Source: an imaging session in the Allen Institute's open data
# A few degrees of gaze decide which cells report a familiar picture

Forty minutes or so into a visual task, two of the most responsive neurons in a patch of mouse visual cortex fell silent. At about the same time the mouse gave up. They look like cells that need attention, but a simpler account fits. Each fired only when the eye pointed slightly to one side, and the mouse had stopped holding its eye there.

The upper layers of this patch represented eight well-learned pictures with very few cells, roughly one strong cell per picture. A code so thin shows every disturbance. A small eye movement could switch a cell on or off between two flashes, and a pause to drink removed most of the response within a second. The mouse's ability to see picture changes survived the silence of these cells, and the population's signal for change survived the mouse's loss of interest.

## The circuit and the experiment

Excitatory neurons in layer 2/3 of primary visual cortex combine input from layer 4, from their neighbours and from other cortical areas, and send the result to higher visual areas. Each sees a limited part of the retinal image, and inhibition keeps most of them quiet most of the time.

Here 89 such cells, 175 µm deep in a 109-day-old male mouse, were imaged 31 times a second with the calcium indicator GCaMP6f. Responses are given as percentage rises in fluorescence. The mouse was head-fixed on a running disc. A natural picture flashed for 250 ms every 750 ms, and licking when the picture changed earned water. About one flash in 25 was omitted. The mouse knew the eight pictures, called A to H here, from 16 earlier sessions. Grey screen and ten showings of a 30-second film followed the hour-long task.

This mouse was a runner, moving during 87% of flashes. In the first 33 minutes of the task it caught 115 of 134 changes, with a median lick time of 0.50 s. It licked on only 2 of 19 sham changes, though premature licks cut short half its trials. After ten patchy minutes it quit, and it answered none of the 96 changes in the last 17 minutes. It was not drowsy: its median speed rose from 32 to 52 cm/s and its pupil widened by 13%.

## Each picture has one leading cell

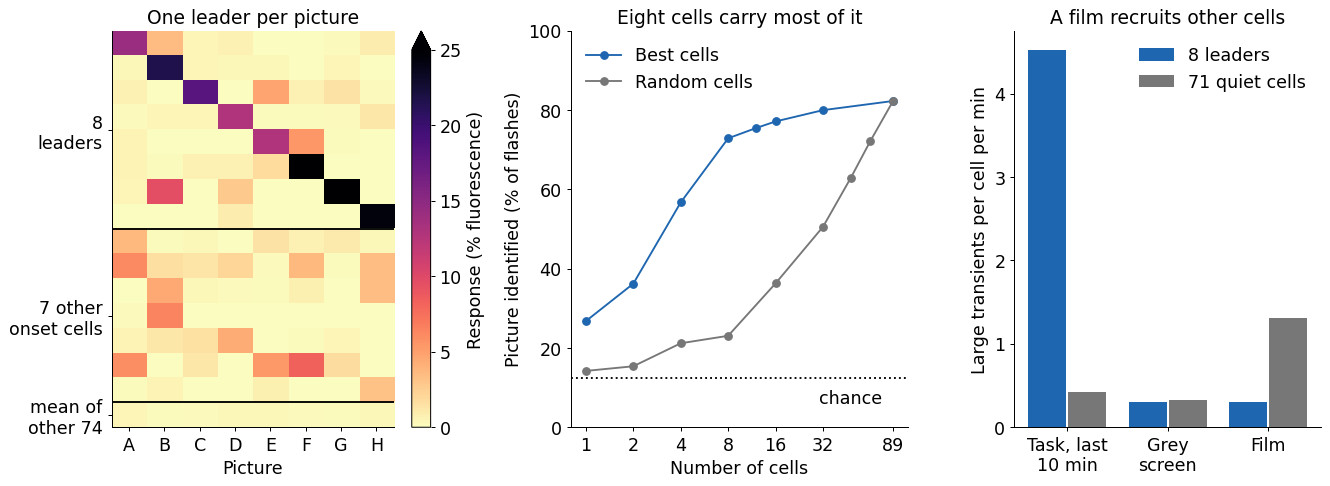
Only 18 of the 89 cells (20%) gave a reliable response averaging more than 3% to any picture. Each picture drove one to five of them. The strongest cell was different for every picture, and it responded 2 to 18 times as strongly as the runner-up, with averages of 13% to 64%. The same eight cells came first in two interleaved halves of the trials. I call them the leaders. They produced 46% of all large calcium transients during the task.

The eight most informative cells identified the picture on 73% of single held-out flashes, against a chance level of 12.5%. All 89 cells together reached 82%. Eight cells drawn at random managed 23%, and it took about 64 random cells to match the best eight. The 71 quiet cells still supported 42%, but the axons and dendrites around them gave 36%, so that faint signal may not be their own.

Many quiet cells were capable of more. At their best moment in the film, 33 cells reliably passed the same 3%, including 27 of those 71. From the end of the task to the film, the quiet cells tripled their rate of large transients, from 0.4 to 1.3 per minute, while the leaders dropped from 4.5 to 0.3, their rate on a grey screen. The average over all cells moved only from 1.0 to 1.3. A similar amount of activity had passed to different cells.

Other work has shown that a few highly responsive cells carry most of the information about a natural image (Yoshida and Ohki, 2020), and that familiar pictures recruit fewer cells than new ones in this task (Garrett et al., 2020). A leader is probably a cell whose preferred feature happens to fall in its receptive field and lifts it above a high threshold. The film offers many more features, and motion too, so its wider reach is no proof that learning thinned the picture code. One leader per picture is also a property of this small sample of cells.

## Small eye movements switch the leaders on and off

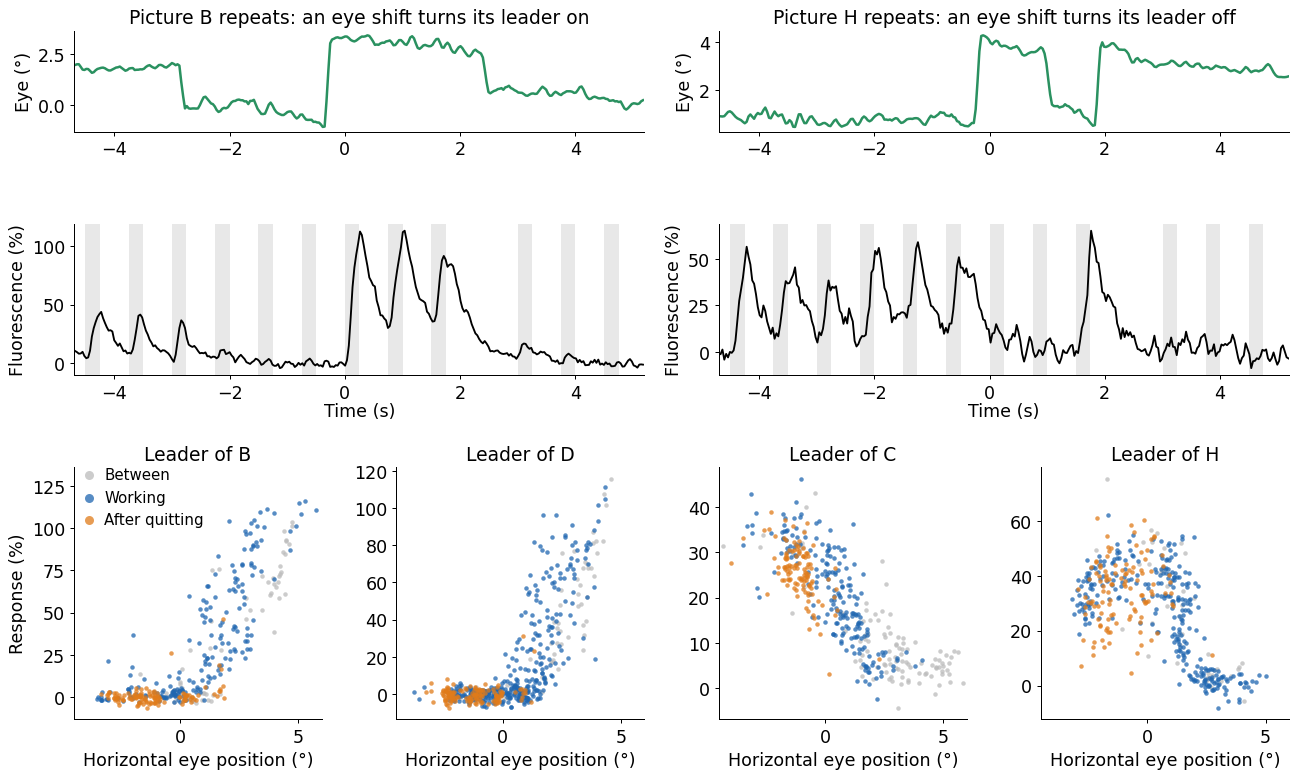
For 90% of flashes the eye lay within a horizontal range of about 6°. Angles here are estimated from the size of the eye in the video and are probably on the low side. That small range spanned the whole output of several cells.

With the mouse running and the eye on one side of its median position, the leader of B responded by 1.5% and the leader of D not at all. With the eye more than 2° to the other side, they responded by 73% and 57%. The leaders of C and H did the opposite. Over the same shift they fell from 27% to 6% and from 36% to 4%.

The switch took a single flash, as the upper traces show (grey bars mark flashes). In these four strongly gaze-sensitive cells, an eye movement of more than 1° towards the preferred side raised the next response to the same picture in 41 of 49 cases, by 29 percentage points on average. A movement away lowered it in 47 of 55 cases, by 18 points. With the eye steady, rises and falls cancelled to within 2 points.

Eye position mattered for 10 of the 18 responsive cells. On held-out trials it explained 78% of the flash-to-flash variance in the leader of B and 76% in the leader of D. The median across leaders was 35%, compared with nothing for pupil size and 5% for running speed in a mouse that seldom stopped. It was not universal: the leader of A showed no dependence and the leader of G little.

Other variables do not replace it. Speed, pupil, eyelid opening, brain movement, elapsed time and repetition together explained a median of 40%, and adding eye position raised this to 61%. Slow drift cannot act between consecutive flashes, and a general rise in arousal would not push cells in opposite directions. Resting fluorescence barely followed the eye, which argues against cells slipping out of focus.

Head-fixed mice are known to make rapid eye movements (Meyer et al., 2020). The likely mechanism is that these slide an edge into or out of a receptive field, and the spike threshold and the indicator turn a modest change of input into a steep change of signal. A direct eye-position input to the cortex cannot be excluded. Either way, much of what looks like noise in these cells is an orderly response to where the eye points.

## After the mouse quits, responses shrink but the message survives

After the mouse quit, its eye settled about 2° away horizontally and 2° vertically. The leader of B fell from an average response of 33% to 1%, and the leader of D from 16% to zero. Both had been nearly silent at those horizontal eye positions while the mouse was still working, as the overlapping blue and orange points above show. The leaders of C and H, which prefer that side, kept responding. Another cell, almost silent before, began to answer picture A, rising from 1% to 14%.

Gaze does not explain everything. Of the 28 reliable pairings of cell and picture, 12 weakened and 3 strengthened, and their summed response fell by 37%. The gaze preferences measured during work predicted the individual changes only moderately (correlation 0.47) and did not predict the overall fall. At matched horizontal eye position the leader of F halved, from 85% to 42%, and the leaders of E and G lost about two thirds. Vertical gaze, a slightly narrower eyelid, long exposure, lost motivation and any drift of focus all came together and cannot be separated here.

The population nevertheless kept most of its information. During running, the picture could be identified on 90% of flashes while the mouse worked and 85% after it quit, with the losses falling mainly on B and G. A changed picture evoked 2.3 times the response to a repeated one during work, and 2.5 times afterwards. The cortex went on announcing changes that the mouse ignored.

The reverse also held. On 29 changes during the working period the new picture's leader gave almost no response, and the mouse licked in time on all 29. Most were changes to D or E, which it never missed while working. The size of the leader's response did not predict reaction time (correlation −0.04). Presumably each eye movement that silences one cell recruits others outside the imaged patch, and the decision to stop working is made further downstream.

## Stopping to drink turns the response down within a second

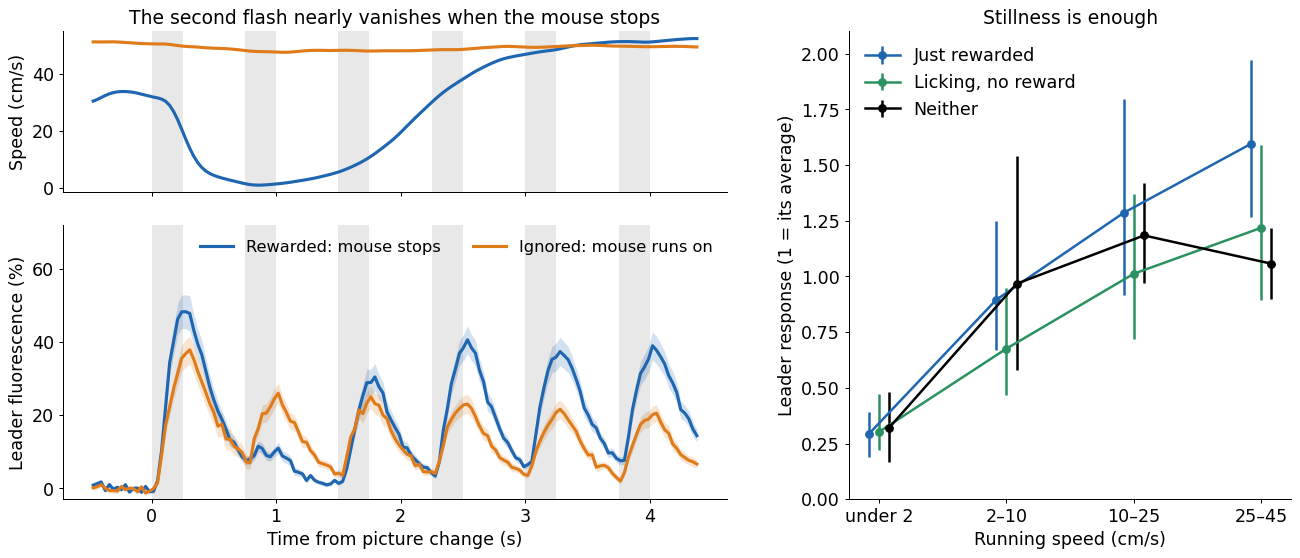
At each rewarded change the mouse braked hard. Its speed halved by about 270 ms and was near 1 cm/s when the new picture flashed for the second time. The leaders' response to that second flash was only 16% of their response to the first, and all eight fell. By the fourth flash the mouse was running again and the response was back to 83%.

Adaptation explains only part of the dip. When the mouse ran through a change late in the session, the second response was 60% of the first. The dip also cost information. Picture identification went from 88% on the rewarded flash to 57% on the next, then recovered to 92% on the fourth. With no stop, it was still 84% on the second flash.

Neither water nor licking was required. In a stationary mouse the leaders gave 0.29 of their average response just after a reward, 0.30 during unrewarded licking, and 0.32 with neither, although the last two values come mostly from longer, later rests with a smaller pupil. Away from licks and rewards, most of the recovery came with the first 10 cm/s. The surrounding mesh of axons and dendrites lost nine tenths of its flash response in drinking stops and half in rests without licking, so the effect reaches well beyond eight cells. At the second flash the pupil had changed by only 1%, the eyelid was as open as before, and eye position predicted no dip.

Two further results qualify this. Brief stops for mistaken licks only roughly halved the next response, so drinking or the length of the stop may add something. And once the mouse ran again after a reward, responses overshot those at similar speeds elsewhere. One possible contributor is the eye, which moved about 1° after rewards, towards the side favoured by the leaders of B and D.

Running is known to amplify visual responses. One proposed route is through VIP interneurons, which inhibit other inhibitory cells (Fu et al., 2014), although that account is incomplete during visual stimulation (Pakan et al., 2016; Dipoppa et al., 2018). Here the difference between running and stillness was about threefold, and it appeared roughly half a second after braking. In a habitual runner, it could easily be put down entirely to reward.

## Some cells hold the picture and others mark its arrival

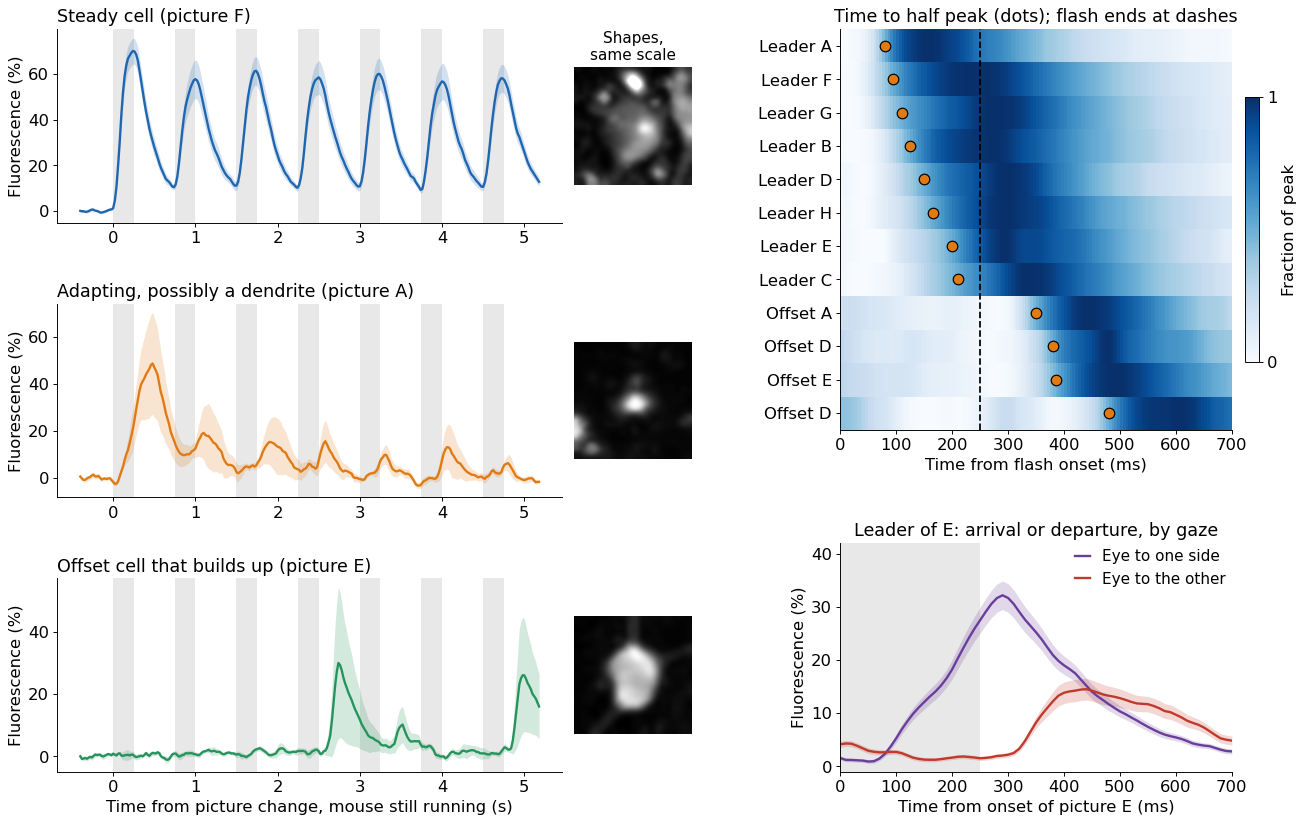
During running, an average of 1.0 cell produced a detectable calcium event in response to a repeated flash, and 2.8 cells in response to a changed one. The population distinguished a change from the flash before it on 74% of held-out cases, where chance is 50%.

Cells contributed unequally. Six leaders were steady, responding 0.9 to 1.5 times as strongly to a change as to later repeats. Five other cells, including the remaining two leaders, responded about two to six times as strongly. These adapting cells fired in irregular bursts, and the difference was statistically secure in three of them. Among the 15 cells that responded to picture onset, the less selective ones tended to adapt more (rank correlation −0.60). Allowing for eye position left the advantage of a change intact.

The three strongest adapters, including the leader of G, appear as bright spots about half as wide as a cell body or less, like the middle example above. They may be dendrites rising from deeper neurons. Without them, a change still drew about 1.7 times the population response to a repeat.

No cell responded reliably to the 184 omitted flashes. The gap did affect the next flash, which drew 1.5 times the population response seen before the omission. Four of the five adapting cells roughly tripled their response, whereas the steady leaders gave 1.0 to 1.4 times their usual one. Lengthening the grey interval from 0.5 to 1.25 s thus made an old picture look partly new.

This memory held little else that could be detected. The identity of the previous picture could not be read from the response to a change (16% correct, within the range of shuffled trials). The pattern fits synapses that weaken with use and recover over a second or two, a mechanism proposed for this task by Hu et al. (2021). My guess is that the contrast between steady and adapting cells lets later areas tell a new picture from a general rise in gain.

## Timing depends on the cell, the picture and the eye

On average the leaders reached half their peak between 80 and 210 ms after picture onset, as the upper right panel above shows. Their order was almost identical in separate halves of the trials (correlation 0.99), but a cell's delay was not fixed. The leader of G took 110 ms for G and 165 ms for B. The leader of C slowed from 175 to 280 ms as the eye left its preferred side. The fastest cells are plausibly driven straight from layer 4, while slower ones may need weaker input to accumulate. The indicator adds its own delay to all these times.

Four cells responded after a particular picture disappeared, reaching half peak 100 to 230 ms into the grey interval. One was the leader of E, which answered the departure of D. Gaze could even reverse its response to its own picture. With the eye to one side it answered the arrival of E, peaking at 32%. About 3° away it ignored the arrival and answered the departure, peaking at 15%. For a cell tuned to local contrast, the removal of a dark patch may resemble the arrival of a bright one. The reversal is what one would expect if the eye slid such a patch across its receptive field.

Unexpectedly, two of the offset cells seemed to need repetition. Even when the mouse kept running, they were silent after the first flash of their picture (under 1%) but averaged 6% and 13% from the fourth flash onward. This rests on 15 and 13 changes and on sporadic large events, and the other two offset cells showed no secure effect of the kind. If it is real, the strong first response of the network may recruit inhibition that holds these cells down until it adapts.

## How far this goes

These are correlations from one plane in one mouse, and the detailed results rest on 18 cells. Calcium imaging misses isolated spikes and exaggerates bursts, so the code is probably less sparse and less switch-like than it appears. About half the cells respond if the threshold is lowered to 1%. Like the three bright spots, the elongated leader of A may be a dendrite, so not every signal need come from a layer 2/3 neuron.

A little screen light reached the detector, shifting fluorescence by up to 2% depending on the picture. It confirmed the stimulus timing to within one imaging frame and was subtracted, along with the glow of surrounding tissue. It does not account for the picture code, because activity in the grey interval just after each flash still identified the picture 81% of the time.

In this patch of cortex, the picture set which cells could respond, the eye selected among many of them, running went with stronger responses, and the last second or two of history decided whether the adapting cells joined in. Any effect of attention on these cells has to be measured against those influences.

